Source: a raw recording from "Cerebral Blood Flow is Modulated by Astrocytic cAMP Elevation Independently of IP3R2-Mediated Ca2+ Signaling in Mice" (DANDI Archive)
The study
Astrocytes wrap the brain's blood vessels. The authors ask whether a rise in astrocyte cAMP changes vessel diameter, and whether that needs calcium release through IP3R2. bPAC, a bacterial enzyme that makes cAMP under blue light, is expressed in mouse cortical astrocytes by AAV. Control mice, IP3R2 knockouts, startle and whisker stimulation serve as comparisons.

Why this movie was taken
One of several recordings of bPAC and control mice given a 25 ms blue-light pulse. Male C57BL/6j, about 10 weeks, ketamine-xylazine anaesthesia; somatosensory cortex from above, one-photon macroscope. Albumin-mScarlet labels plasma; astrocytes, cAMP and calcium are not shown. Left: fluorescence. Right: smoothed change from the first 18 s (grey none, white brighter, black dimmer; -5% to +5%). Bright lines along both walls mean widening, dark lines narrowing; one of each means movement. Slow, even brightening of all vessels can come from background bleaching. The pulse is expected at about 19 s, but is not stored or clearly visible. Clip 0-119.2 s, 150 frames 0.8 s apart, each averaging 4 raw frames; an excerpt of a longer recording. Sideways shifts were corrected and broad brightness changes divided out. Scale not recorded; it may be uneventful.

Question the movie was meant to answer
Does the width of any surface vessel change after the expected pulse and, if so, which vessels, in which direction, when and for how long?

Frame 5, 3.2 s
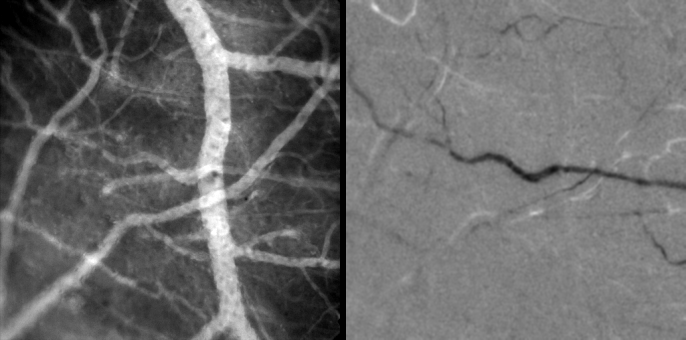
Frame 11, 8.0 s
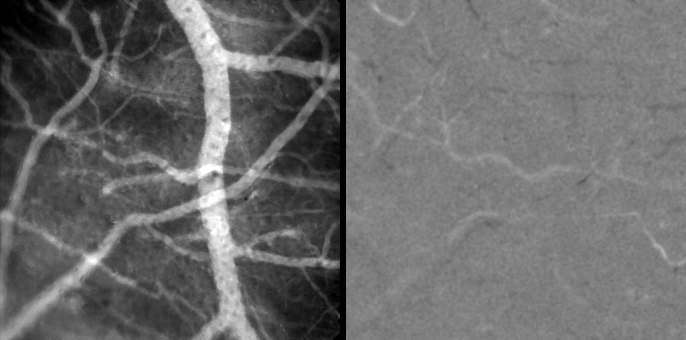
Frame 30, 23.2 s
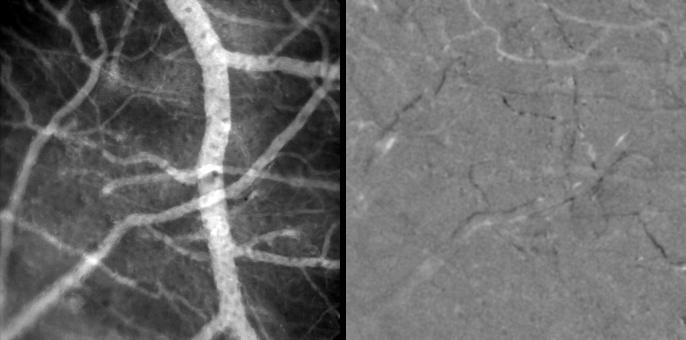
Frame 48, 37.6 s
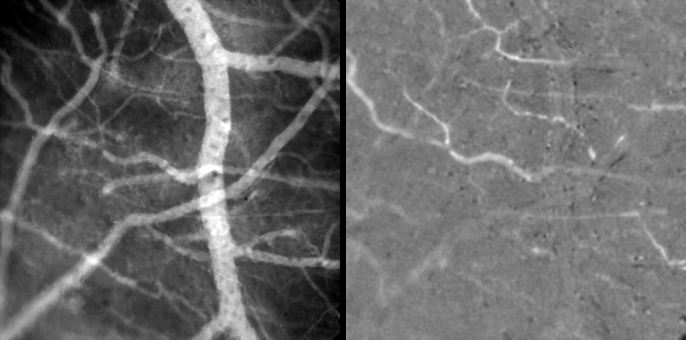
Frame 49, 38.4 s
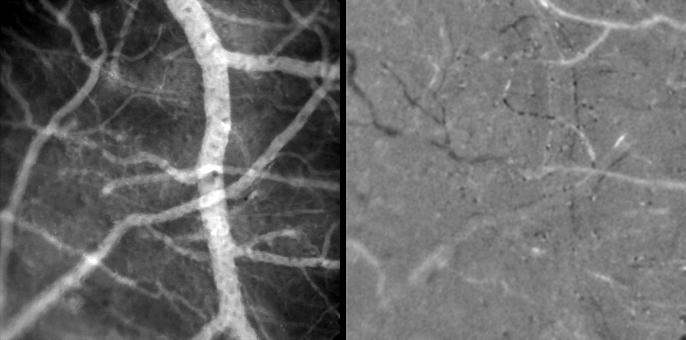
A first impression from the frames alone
Sign asymmetry at the trunk crossing suggests the winding vessel lies above the vein. Seen: plasma-rich stretches in the winding vessel fade or step down abruptly where it meets the trunk and its side branch (50.4, 57.6, 61.6, 81.6, 115.2 s), whereas red-cell-rich stretches stay dark across the trunk and at 102.4 s are darkest over it (also 3.2, 39.2 s). Known: haemoglobin absorbs excitation and emission light, and percent change shrinks where a bright vessel overlaps. Inference: extra plasma in a thin vessel adds little over a bright trunk, but red cells lying above the trunk would shadow the trunk's own fluorescence. That would put this vessel superficial to the vein and strengthen the summary's dural-vessel possibility. It also means some apparent 'stops at the trunk' could be projection, not the front position.

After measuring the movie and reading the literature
Plasma and red-cell slugs cross vein alike
Bright (plasma-rich) and dark (red-cell-rich) stretches of blood in one winding surface vessel pass the big vein at about equal strength, so the reported difference is not confirmed; whether the vessel lies above the vein is likely but untested.

The limits come first. No depth stack exists, so whether this winding vessel lies above the vein, or in the dura, cannot be tested here. Event counts also lean slightly toward the reader: the trunk was at least as strong as its flanks in 23 of 28 bright events and 25 of 26 dark ones (p=0.19), and without trend removal the bright/dark ratio is 0.94 [0.87-1.03].

Blood in this vessel is unevenly mixed. Red-cell-rich stretches look dark, plasma-rich ones bright, and both move left to right across a bright vein (right flank against left flank one frame earlier, r=0.85). The reader thought bright ones faded at the vein while dark ones persisted.

A clear asymmetry is not there. With slow trends removed, both signs cross with gain 1.23 relative to vessel beside the trunk, ratio 1.00 [0.93-1.06]. Artificially weakening bright stretches to 0.7 was detected by a lag-regression test (0.82 against 1.12 in real data). A small loss, up to about 13%, is not excluded. The side branch shows none (1.64 bright, 1.52 dark).

Averaging and display can produce the impression. Each frame averages 0.8 s, so a boundary is often caught partway: at 50.4 and 57.6 s the bright stretch reached the trunk one frame later. At 61.6 and 81.6 s the trunk equalled or exceeded the left flank; at 115.2 s the brightness is mostly slow baseline. At 102.4 s the trunk looked darkest because it had drifted 0.94% below the branch; drift removed, both read -2.9%.

The reasoning about depth also needs changing. A vessel above the vein should unmask it with fewer red cells as it shadows it with more, so depth should alter both signs (inference). Percent gain is held across the trunk (1.04), where simple addition predicts about 0.83, just below the 36 off-trunk windows (0.86-1.19). Two other thin vessels over this trunk give 1.11 and 1.20. That favours 'above', about 0.7. Against: 46% of trunk-crossing pixels are clipped in the left panel, making raw gains and brightness ratios there lower bounds, and gain elsewhere departs from brightness (1.29 against 1.08 in the control movie), so calibre or focus contributes.

In two other movies with a measurable crossing, neither shows bright fading (0.99; 1.04-1.08). The nearest paper opened, PMC10487464, uses the same label through skull thinned until dural vessels show; it makes a dural vessel plausible, not shown. The source paper was not retrievable. Nothing new is established.

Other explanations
1. True bright-only fading. For: untrended ratio 0.94 [0.87-1.03], event counts leaning that way (p 0.17-0.28). Against: detrended ratio 1.00 and injection control. A large effect (30%) 0.03; a small one (under 13%) 0.12.
2. Percent dilution over a bright trunk. Against: percent gain is 1.04 across the trunk, not reduced; it would act on both signs anyway. 0.03 as the cause of the asymmetry.
3. Vessel beneath the vein. Against: raw gain for both signs is not reduced (1.23). 0.1.
4. Calibre or focus changes set the gain, leaving depth open. For: off-trunk gain varies 0.82-1.16, and control-movie gains exceed brightness. Against: three of three thin vessels traced right across this trunk hold or raise percent gain (1.04, 1.11, 1.20). 0.2.
5. Clipping or motion. Left-panel clipping (46% of trunk-crossing pixels) makes raw gains lower bounds; it cannot create the right-panel signal, which is unclipped there. Subtracting neighbouring tissue keeps the wide-flank result (1.59 against 1.49).

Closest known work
PMC10487464 is nearest (passages opened): same plasma label, thinned skull, macroscope, skull thinned until 'dural vessels are observable'. It makes dural vessels in view plausible; no haematocrit or depth-order test in the passages read.
PMC9606131 (passages opened): the plasma label; no crossing analysis in the passages read.
PMC3938546 (passages opened): rat meningeal and cortical vessels separated by two-photon stacks, the direct answer to depth.
PMC4181491 (opened): dural and pial diameters by two-photon.
PMC12119086 (opened, search words unmatched; abstract opening): haemodynamic occlusion alters fluorescence; same principle, different use.
Left as new: nothing established; only the untested idea in novel_case.

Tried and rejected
Percent and raw units; core and core minus tissue; no detrending and 15-, 31-, 61-frame windows; lag regression; close and wide flanks; event counts; sliding same-shape windows along the path. Withdrawn from my first draft: (1) the 0.23% whole-image clipping figure, since 46% of trunk-crossing pixels in the left panel are clipped; (2) raw gain 'rising in step with brightness' as independent evidence, because raw gain is percent gain times brightness, so percent gain is used; (3) 'gain does not rise at the diagonal vessel': with close flanks it is 1.13 bright, 0.99 dark against brightness 1.12. Low-signal stretches at hand-placed path points were not used. Edge displacement as a dural test was not attempted, as the movie is already shift-corrected.

